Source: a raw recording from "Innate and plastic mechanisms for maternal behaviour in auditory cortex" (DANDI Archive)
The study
The authors image calcium in excitatory or inhibitory neurons of the auditory cortex of female mice while playing pure tones, recorded pup distress calls, or calls morphed in tempo. They compare pup-naive virgins with females experienced with pups, and ask how much of the cortex's sensitivity to pup calls is innate and how experience and oxytocin shape it.

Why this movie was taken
It is one of many recordings in the collection, here of responses to pure tones in half-octave steps. It was not chosen for what it shows and may be uneventful. Mouse EV38 (C57BL/6) is a virgin female co-housed with a mother and litter; left auditory cortex, in vivo. Two-photon imaging of a calcium indicator (not named) in excitatory neurons; a cell brightens as calcium rises with firing. One grey panel, 3.9 frames per second, 59.14 s, an excerpt (raw frames 400-633 of 1450). Sound times are not stored, so brightening cannot be tied to a given tone. Each frame is a centred running mean of 3 (0.8 s), lightly smoothed, with fixed contrast (gamma 0.85), enlarged 1.5-fold; motion and bleaching are uncorrected. Scale not recorded; the picture may be rotated or mirrored.

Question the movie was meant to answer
Do excitatory neurons in this field change in brightness while tones are played, and if so which ones, when, and separately or together?

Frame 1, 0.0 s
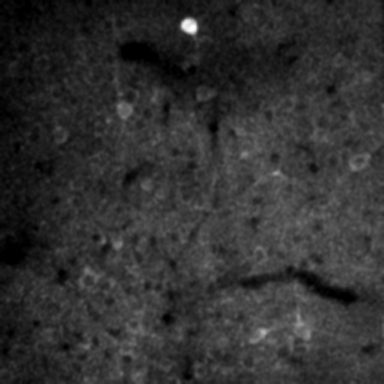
Most excitatory neurons in this patch of auditory cortex look quiet: only a few cell bodies stand out from a dim, even haze of neuropil, the mesh of labelled dendrites and axons between them. One frame cannot separate low firing from weak indicator expression, so this is only a baseline.

Several neurons appear as rings, such as the one to the right of centre, because the indicator fills the cytoplasm and is largely kept out of the nucleus. Two brighter cells lie below the long blood vessel, one with a process rising from its soma, probably an apical dendrite. The brightest soma, near the upper vessel, is filled throughout. It may be firing strongly, but such filled cells are often overloaded with indicator or unhealthy, so only a change over time would show activity. Vessels and unlabelled cell bodies stay dark because they contain no indicator.

In auditory cortex generally, tones reach these cells through thalamic and local excitatory input, shaped by inhibition. Spikes open voltage-gated calcium channels, and calcium rises quickly, then clears over about a second. Neighbouring cells often prefer different frequencies, and responses are sparse and vary between trials. The recording asks which cells brighten during tones, and whether alone or together, in a virgin experienced with pups.

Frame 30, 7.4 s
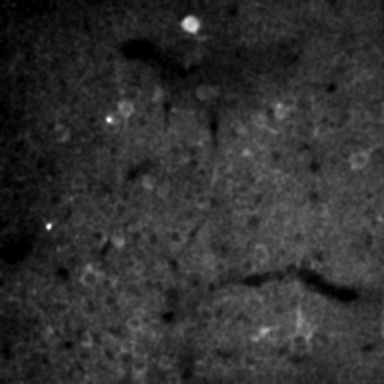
Excitatory neurons fire here sparsely and mostly at different times. One group low in the field, left of the long vessel, brightens first: its soma peaks near 0.8 s, and thin processes fanning from it, probably its dendrites, are still bright at 1.3 s. Most of this is gone by 2.6 s, as expected when calcium enters during a short burst and is then pumped out. A soma in the upper right brightens later, from 6.1 s, peaks near 6.7 s and is still visible at 7.4 s.

Compact points much smaller than somata also light up separately: one at lower left at 1.3 s that decays over the next seconds, one beside an upper-left soma from about 4.1 s, and another at left by 7.4 s. These are probably dendrites crossing the plane or axonal swellings, whose parent cells may lie outside it. The neighbouring upper-left soma does not flare with its point.

The brightest soma is not constant. It dims by about a third over the first four seconds while the neuropil around it stays level, then starts to brighten again at 7.4 s. It is therefore probably clearing calcium from an earlier burst, so indicator overload alone does not explain its brightness. Nothing here shows that tones drove these events.

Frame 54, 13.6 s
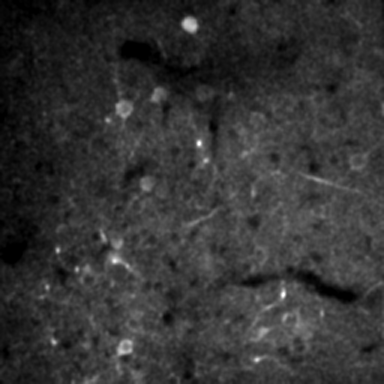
The patch moves from isolated firing to a broader, nearly simultaneous activation. The filled soma fires twice early on, brightening at about 8 s and again to the display limit at 9.7-10.0 s, then dims slowly through 13.6 s, so it is a responsive cell. A compact point with an attached process right of centre lights by 8.4 s and fades by 10.5 s, probably calcium in one dendrite or axon. The upper-left soma then fires: at 11.5 s its cytoplasmic ring and the processes above and below it are bright, and they are already dimmer at 12.5 s. Its neighbouring point was strongest at 9.5 s and is weak when the soma peaks, so the two probably belong to different neurons.

The tissue shifts briefly between about 9 and 11.5 s. Points below the long vessel and a curved process at its right end appear only near 10.5-11 s, so movement probably helped bring them into view.

By 13.6 s a soma low in the field, two upper-left somata and many scattered points and long processes are brighter together. The tissue has settled by then: the vessels and the cell with the rising process keep their shapes while fine neurites light up beside them. Calcium entry is therefore the better explanation, and shared input, from a tone or from spontaneous population activity, could recruit cells this way.

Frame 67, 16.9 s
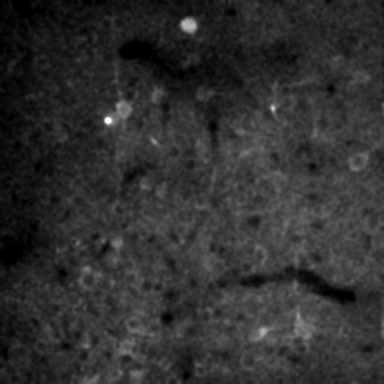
The broad activation ends within about a second, and the patch returns to sparse, separate events. Most of the points and long processes lit at 13.6 s have faded by 14.6 s, while the soma low in the field dims more slowly and is still visible as a ring at 15.4 s. Thin processes probably clear calcium faster because they have more membrane for their volume. The tissue shows no shift as the event ends, and the cells below the long vessel keep their outlines while the neurites around them fade, so this was probably real, shared firing.

The filled soma fires again, rising from 14.1 s to a peak near 14.8 s, then declining. By 15.4 s the point beside the upper-left soma also flares again, and it stays bright through 16.9 s, suggesting repeated spikes rather than one brief burst. The upper-left soma does not flare with it, strengthening the case for separate neurons. A lower-left point lights briefly around 15.9 s, and a point with fine branches appears at upper right by 16.9 s, probably a dendrite. No tone can be assigned to any of these.

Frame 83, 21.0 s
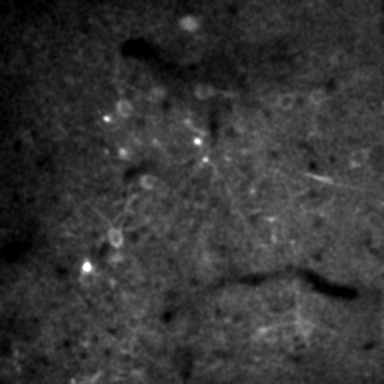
The patch stays quiet for about three seconds, then changes abruptly between 20.2 and 21.0 s. First, the point beside the upper-left soma decays steadily from 17.7 s, as calcium is cleared after its burst. The branched point at upper right fades more slowly than most, and the soma low in the field brightens briefly at 18.2 s. The filled soma dims slowly through the whole interval, still clearing calcium from its last burst.

At 21.0 s several points in the upper centre and lower left light together, a different lower-left soma shows a sharp ring with processes fanning above it, and a straight process appears at right. Part of this is a shift of the imaging plane: the right-hand ring loses part of its outline, and long processes replace the cell shapes below the vessel. However, the upper-centre points also lit at 13.6 s, when the tissue was still, as did a straight process in the same area. The same neurites are therefore probably active again rather than merely newly in view. Movement and arousal often accompany cortical firing, so one state change could drive both the shift and the activity.

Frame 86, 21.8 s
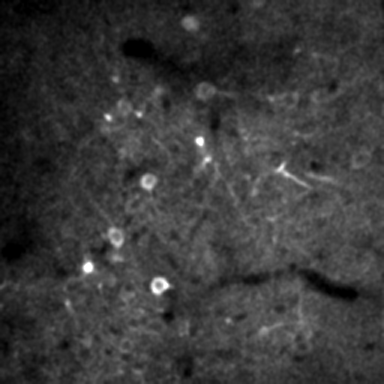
A second set of neurons now fires as the first begins to fade, so this activation is staggered rather than a single synchronous burst. The lower-left soma peaks around 21.2-21.5 s and dims by 21.8 s, along with the fan of processes above it. Meanwhile a soma just below the upper-left group brightens in place, keeping its outline, and one near the left end of the long vessel goes from barely detectable to a bright ring by 21.5 s, brighter still at 21.8 s. Calcium in both cytoplasms is probably building up over several spikes, though the running mean also blurs a sharp onset.

A branched process at right lights up too, probably a dendrite, while the straight one beside it fades. The upper-centre points stay bright.

The vessels hold position, but outlines below the long vessel keep changing, so some drift in depth may contribute. Still, neighbours changing in opposite directions are hard to explain by brightness artefacts alone and favour real firing, whether evoked by sound or linked to movement.

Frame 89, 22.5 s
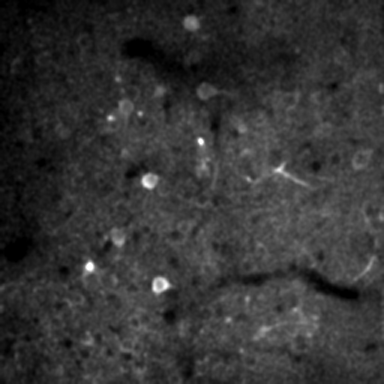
The second set of neurons stays active while the first keeps clearing calcium. The soma near the left end of the long vessel and the one below the upper-left group remain bright, whereas the lower-left soma falls steadily to a faint shape by 22.5 s. The upper-centre points shrink and dim, and the branched process at right fades more slowly. This difference in timing between neighbours still favours separate bouts of firing.

The imaging depth is also changing. Several somata lose their dark nuclear centre at about the same time, including the active one below the upper-left group and the dim one in the upper centre. The plane is probably now cutting nearer the edge of these cells; calcium entering all their nuclei together is less likely. The right-hand ring regains its outline and the filled soma sharpens, so part of the fading may be tissue returning toward its earlier position. A process appearing above the right end of the long vessel from about 22.0 s could be active or newly in plane.

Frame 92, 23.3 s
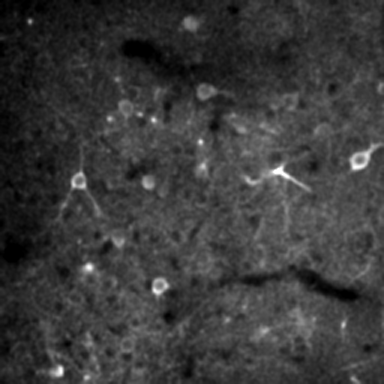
A third set of neurons fires nearly together, within about half a second, while the second set clears its calcium. The right-hand ring already had an outline at 22.8 s and then brightens strongly in place, along with the process leaving its soma, which makes it the clearest case of firing. At left, a soma that was not distinguishable at 22.8 s appears by 23.0 s with three thin dendrites, and all are brighter by 23.3 s. Spikes spreading back from the soma probably opened calcium channels along these dendrites.

The branched process at right, which I described as fading, brightens again and shows more branches, suggesting a second burst. A bright soma or thick process also appears at the lower left edge.

The soma below the upper-left group dims sharply, and the one by the long vessel dims less. Nuclear centres reappear in some cells, so the depth is still shifting, but this cannot easily explain such selective brightening. Shared input is plausible, though no tone can be assigned.

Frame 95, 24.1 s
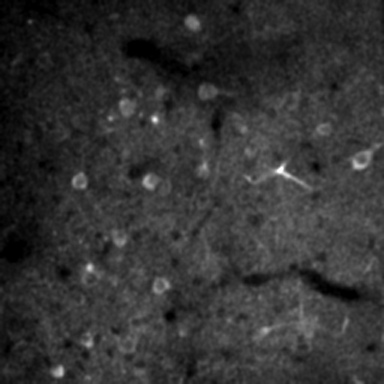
The third set of neurons stops firing and clears its calcium, and no new set clearly replaces it. The right-hand ring dims steadily from 23.6 s while keeping its outline, and its process fades with it, so falling calcium is the best explanation there. The soma near the left end of the long vessel also fades in place. The branched process at right thins and loses its faint descending branch, but its branch point is still bright at 24.1 s, suggesting a larger or later calcium load.

The left soma peaks at about 23.6 s. Its three dendrites are nearly gone by 24.1 s, as fast clearance from thin processes would predict, while the soma dims in place at about the same size. This rise and decay, matched in time to the right-hand ring, support real firing. Its nuclear centre becomes less distinct, and the cell with a rising process reappears below the long vessel, so the tissue is probably still moving slightly in depth, which may hasten the fading. The surrounding neuropil dims too, from either cause.

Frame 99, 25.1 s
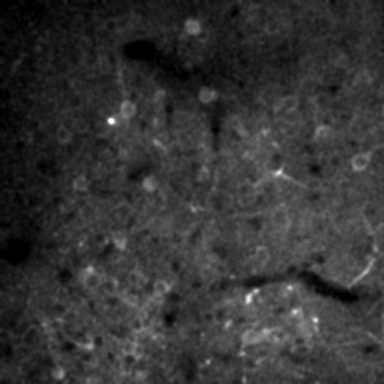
The imaging plane shifts again as the third set of neurons finishes clearing its calcium, so the tissue's return to its earlier depth at 24.1 s did not last. Below the long vessel, the cell with the rising process gives way to intense points by 24.6 s, and a ring-shaped soma appears just above the vessel by 24.8 s. The vessel's left part narrows and lengthens, and the lower-left neuropil resolves into a mesh around unlabelled cell bodies. The intense points could be active dendrites or axons, but their abrupt arrival in a changing plane is weak evidence for firing.

The left soma fades quickly, mostly by 24.6 s, while the right-hand ring and branched process dim more gradually; falling calcium and the depth change both probably contribute.

The point beside the upper-left soma is the best candidate for new activity: it is already faintly visible, then flares at 24.8 s and is brighter still at 25.1 s. It has flared before, and again the neighbouring soma does not flare with it. A curved process beside the vessel's right end lengthens and brightens from 24.3 s, from calcium entry, movement into the plane, or both.

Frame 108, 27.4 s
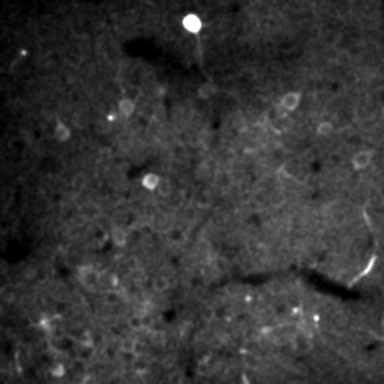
A new set of neurons fires in sequence, led by the filled soma near the upper vessel. It is dim at 25.9 s, brighter at 26.1 s, and by 26.6 s so bright that it reaches the display limit, where it stays through 27.4 s. A thin process descending from it, probably a dendrite, lights too. This is probably a strong burst of spikes, the clearest so far from this cell, which is responsive even if it expresses a lot of indicator.

The soma below the upper-left group rises over the same period, its ring sharpening by 26.6 s, and is already dimming by 27.4 s. By 27.1 s an upper-right ring brightens, as does, faintly, a soma to the left of the upper-left group, which is not the left soma that fired at 23.3 s. The curved process beside the vessel's right end weakens, then brightens from 26.1 s.

Meanwhile the branched process has mostly faded by 25.6 s, and the upper-left point decays after 25.9 s. Points below the long vessel fade and partly return, so depth still shifts, but the filled soma's change is too large and selective for that alone.

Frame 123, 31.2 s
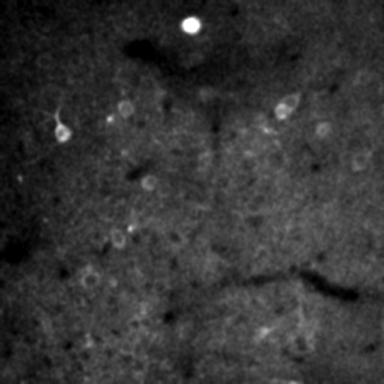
Excitatory neurons keep firing one after another, each handing over to a cell elsewhere. The soma below the upper-left group has cleared most of its calcium by 28.2 s, when a soma pressed against the upper-right ring lights strongly. It stays bright to about 29.5 s and fades by 30.0 s, while the ring beside it shows no matching flare.

A branched process in the left half of the field brightens at 28.7 s, peaks around 29.2-30.0 s and then fades, its brightest point last. It is probably a dendrite carrying calcium from spikes or strong local input. It reaches toward the soma below the upper-left group, but that soma is dim throughout, so the parent is probably another cell.

Between 30.7 and 31.2 s the soma to the left of the upper-left group, faint at 27.1 s, becomes a sharp ring with dendrites. It is a different neuron from the left soma that fired at 23.3 s, which lies lower and stays dark. Nearby somata keep their outlines, so this is probably firing.

The curved process and the points below the vessel vanish by 30.0 s, partly from shifting depth. The filled soma stays at the display limit, hiding any decline, though its descending process has faded.

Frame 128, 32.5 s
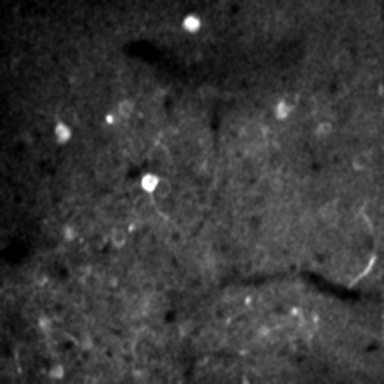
The soma below the upper-left group fires strongly as the left soma passes its peak, another staggered handover. Its ring changes little until 31.7 s, brightens by 32.0 s and nearly reaches the display limit by 32.5 s. A descending process, probably a dendrite, emerges at 32.3 s and is clearer at 32.5 s, as expected if spikes open calcium channels there too. A faint ring touching this soma stays dim, so even direct neighbours are recruited separately.

The left soma brightens until about 31.7 s, then loses its dendrite and dark nuclear centre. Calcium clearance and a shift in depth both probably contribute.

The upper-left point flares again from 31.5 s while its neighbouring soma stays level, adding to the evidence that they are separate neurons.

Depth is clearly shifting: the lower-left ring loses its outline, and the curved process and points below the vessel return at 32.0-32.3 s. Their recurring together suggests repeated tissue movement, perhaps alongside real activity.

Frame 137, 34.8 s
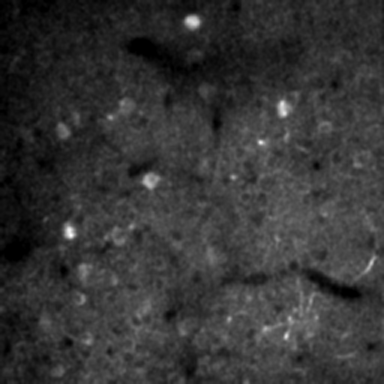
Firing passes to two other neurons while the soma below the upper-left group clears its calcium. That soma is brightest at 32.5-32.8 s, then dims through 34.8 s. Its dendrite is gone by 33.3 s, but the dim ring touching it disappears too, so a depth shift probably adds to fast clearance. The left soma and the upper-left point also decline.

The soma pressed against the upper-right ring flares again by 33.3 s, stays strong through 34.3 s and dims by 34.8 s. A compact soma to the left of a dim ring, in the lower half of the field, is already up by 32.8 s, holds there, then climbs again from 33.8 s to a peak near 34.6 s, probably two bursts whose calcium adds. Its ring-shaped neighbour barely changes, which favours selective firing.

The filled soma now falls below the display limit, consistent with slow clearance after its burst, though its flattened outline suggests depth change as well. Fine branches below the long vessel, clear by 34.3 s, are probably dendrites or axons, either active or newly in plane.

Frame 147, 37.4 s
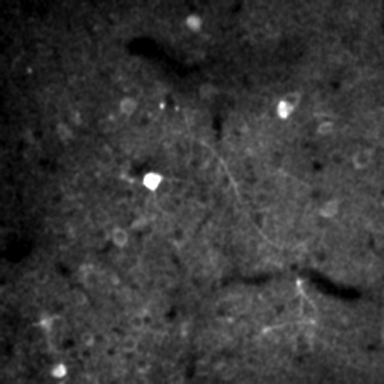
The soma below the upper-left group fires its strongest burst so far, joined by two neurons near the lower-left edge. Its ring brightens at 35.6 s; by 36.1 s the soma reaches the display limit and a branched dendrite lights below it, probably as spikes spread back and open calcium channels. That dendrite is almost dark by 37.4 s while the soma stays saturated, as expected if thin processes clear calcium faster. The faint ring touching it stays dim, so recruitment is again selective. The two lower-left cells, one with radiating processes, are bright by 36.1 s; the processes fade more than the compact soma.

Meanwhile the compact left soma clears its calcium, and the filled soma keeps dimming slowly.

By 37.4 s the soma pressed against the upper-right ring flares again. A long, thin neurite also appears across the centre, and the branched process below the vessel brightens. These could be active axons or dendrites, though a depth shift may contribute.

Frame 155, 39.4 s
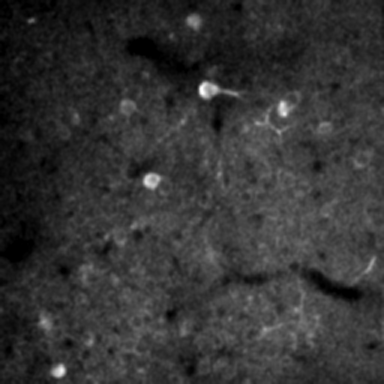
A previously quiet neuron in the upper centre fires as the two brightest somata clear their calcium. At 38.7 s its soma is a dim ring with a faint process leading off to the right; by 39.2 s both are bright. The ring keeps its position and size as it brightens, so this is probably a burst of spikes, with calcium also entering a proximal dendrite. The cell's outline was lost at 38.1-38.4 s, so a depth shift explains its return, but less well its brightening.

Also by 39.2 s, a branched process lights beside the upper-right pair and fine processes appear near the centre, perhaps dendrites or axons sharing input with this cell, though none visibly connects to it.

The soma below the upper-left group regains a darker nuclear centre as it dims, and the soma pressed against the upper-right ring fades after 38.7 s. The long central neurite strengthens at 37.6 s but is almost gone by 38.1 s, through clearance, depth change or both. A short process near the vessel's right end brightens from 38.4 s.

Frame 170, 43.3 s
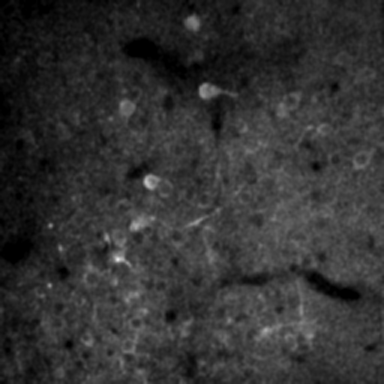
The soma below the upper-left group fires another brief burst after most of the previously active neurons have cleared their calcium. It rises slightly at 39.9 s, dims to 42.0 s, then brightens by 42.5 s as a ring with two dendrites ascending and a beaded process below. The soma was in view throughout, so spikes spreading back into its dendrites probably explain this better than a depth shift. By 43.3 s the dendrites are dark and the soma is dimmer, while the faint ring touching it again shows no flare.

The upper-centre neuron decays over roughly two seconds, its dendrite remaining faintly visible. The soma against the upper-right ring is still bright at 39.9 s, then fades by 42.0 s. Its neighbouring branched process is almost gone within half a second, probably through both clearance and movement.

A branched group low in the left half of the field lights at about 41.2 s, and points at far left around 41.5-42.0 s; activity then appears nearer the left-hand somata, with a compact branched structure at 43.3 s. A short oblique process near the centre brightens with it. This is not the long neurite of 37.6 s, which took another course. Both the compact structure and the oblique process also lit together at 13.6 s, so they probably share input or belong to one neuron, and calcium entry explains their return better than depth change.

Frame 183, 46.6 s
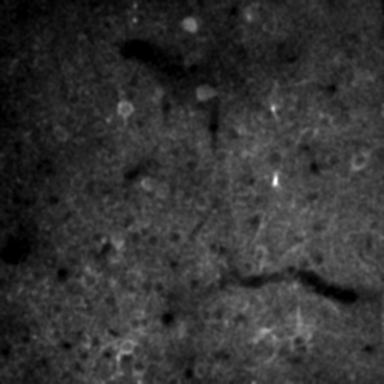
The patch falls nearly silent for about two seconds, then activity breaks out abruptly in a different group between 46.1 and 46.6 s. First, the compact branched structure near the left-hand somata peaks at 43.8 s and is largely dim by 45.1 s, as expected when calcium is cleared after a short burst. The soma below the upper-left group fades slowly in place from its last burst, with no new flare, so falling calcium explains it well.

The short oblique process near the centre fades with the compact structure and is gone by about 44.6 s. A dark slit beside it, probably a capillary, then shows more clearly, as it would once the bright process next to it went dark.

At 46.6 s two intense points light on the right side, the upper one with fine processes, and a soma low in the field brightens as a ring with radiating processes. The upper point has the same form and place as the branched point at 18.2 s, so the same dendrite is probably active again. The tissue is drifting slowly back toward its earlier position, which probably explains why the upper-right pair and the rightward process of the upper-centre soma fade from view. There is no abrupt shift at 46.6 s, so the new points are probably real activity. Shared input remains unproven.

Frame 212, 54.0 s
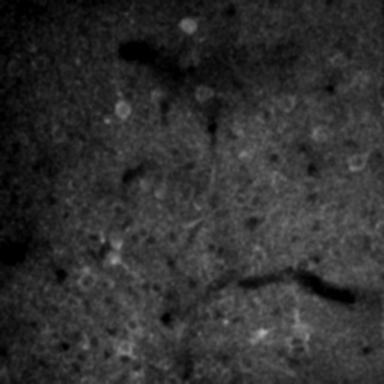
The activity that broke out at 46.6 s spreads for about a second and then dies away, leaving brief events in thin processes. A soma beside the left end of the upper vessel fires once: its ring and one process appear from 47.1 s, peak near 47.5 s and are mostly gone by 48.1 s. The lower right-hand point collapses by 47.9 s to a dim process still in view, so falling calcium explains its loss better than movement and its 46.6 s flash was probably real. Meanwhile the upper point extends into bright branches, probably a dendrite carrying more calcium, and fades by 50.2 s.

Also by 47.9 s, the point beside the upper-left soma flares again without that soma, and beaded points light at lower left. At 52.7 s a left-hand point and a process at the far right edge flash; both are dark by 54.0 s.

The short oblique process near the centre and the compact left-hand structure brighten together twice more, at about 50.5 and 54.0 s, and dim between. The tissue is steady now, so this repeated pairing is probably calcium, either in two parts of one neuron or in two neurons sharing input.

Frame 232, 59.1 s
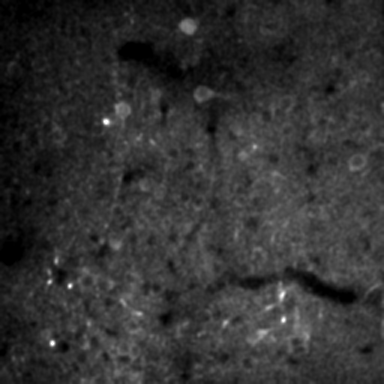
Two short, widespread activations break the quiet, and both are strongest in thin processes. At 55.8 s a branch point right of centre lights with several radiating processes, probably dendrites, while points and processes light at lower left, below the long vessel and above the upper-left soma. Most have faded by 56.6 s. This is the same branched process that lit at 23.3 s, so one neurite probably fired again. The branch point stays faintly visible afterwards and the right-hand ring keeps its outline, so calcium entry explains this better than movement. The filled soma brightens at the same time, peaks near 56.3 s and dims over the following seconds, further evidence that it can fire and that somata clear calcium more slowly.

By 58.4 s the point beside the upper-left soma flares, again without that soma. At 59.1 s compact points at lower left and below the vessel join it. The points below the vessel repeat the pattern seen at 13.6 s, so a recurring group of neurites is probably active. The upper-centre neuron's rightward process also returns, perhaps through a slight shift. Shared input, from tones or from arousal, could recruit such scattered groups, but without sound times the movie shows only that these neurons are active, both separately and in loose groups.

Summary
Excitatory neurons in this patch of auditory cortex fire in sparse, mostly staggered bursts. Spikes admit calcium, which brightens the soma and often its dendrites; the dendrites usually dim first, probably because thin processes clear calcium faster.

Until about 20 s, many events are brief flashes in points and processes, but somata fire too: the soma against the upper-right ring at 6.7 s, the filled soma near the upper vessel at about 8, 10 and 14.8 s, and the upper-left soma at 11.5 s. A broader activation comes at 13.6 s. From 21.0 to about 43 s somata dominate: the soma near the long vessel's left end at about 22 s, the right-hand ring and a left soma at 23.6 s, the filled soma at 26-27 s, a second left soma at 31.7 s, and the upper-centre neuron at 39.2 s. The soma below the upper-left group fires repeatedly, most strongly at 36-38 s. Another outbreak comes at 46.6 s, with one soma at 47.5 s, then short activations strongest in thin processes at 55.8 and 59.1 s.

The imaging plane is not displaced throughout. It shifts briefly at about 4 s and 9-11.5 s, is steady from 12 to 20 s, is displaced and unsettled from about 20.7 s, most of all to 34 s, then returns gradually and is steady again from about 48 s. Only in the displaced periods could many cells and processes appear or vanish without firing.

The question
The movie answers this partly. Excitatory neurons do change brightness, and several do so in place and selectively. The clearest are the soma below the upper-left group (about 22, 26.9, 32.8, 36.1-38, 39.9 and 42.5 s), the filled soma (about 8, 10, 14.8, 26-31 and 56.3 s), the upper-left soma (11.5 s), the right-hand ring (23.6 s) and the soma pressed against the upper-right ring (6.7, 28-29.5, 33.8 and 38 s). Most fire separately or in sequence. Looser groups light together at 13.6, 21.0, 46.6, 55.8 and 59.1 s. Only the 21.0 s group coincides with a clear shift in depth, and part of that group had already lit at 13.6 s, so real shared activity is likely. Without sound times, the movie cannot show whether tones drove any event, or whether any cell prefers a frequency.

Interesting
1. The point beside the upper-left soma flares repeatedly (about 6, 9.5, 15.5-18, 21.5, 25, 29, 32, 47.5 and 58.5 s), while that soma fires clearly only at 11.5 s. It is probably a dendrite or axonal swelling of another neuron, perhaps with a recurrent input. I am fairly sure it is separate, but unsure what it is. Volume imaging could trace its parent, and sound times could test for locking.

2. The same thin processes light up again in the same patterns: the upper-centre points at 13.6 and 21.0 s, neurites below the long vessel at 13.6 and 59.1 s, the branched process at 23.6 and 55.8 s, and a left-hand structure paired with a central oblique process at about 13.5, 43.6, 50.5 and 54 s. Recurring input, or parts of one neuron, could explain this. The recurrence is clear, but its cause is unknown. Sound times, and tracing the processes in volume, would test it.

3. The soma below the upper-left group bursts repeatedly while the faint ring touching it stays dim. Neighbours may differ in tuning, excitability or indicator level. Selective firing is likely, but the cause is unknown. Tuning curves, targeted patch recording and a reference label would separate these.

4. The period rich in somatic firing (21-43 s) coincides with a displaced plane. Arousal or movement might drive both, or the displaced plane might simply cut through more active cells. The coincidence is clear, but its cause is uncertain. Pupil and movement tracking, with depth correction or a calcium-insensitive marker, would test it.

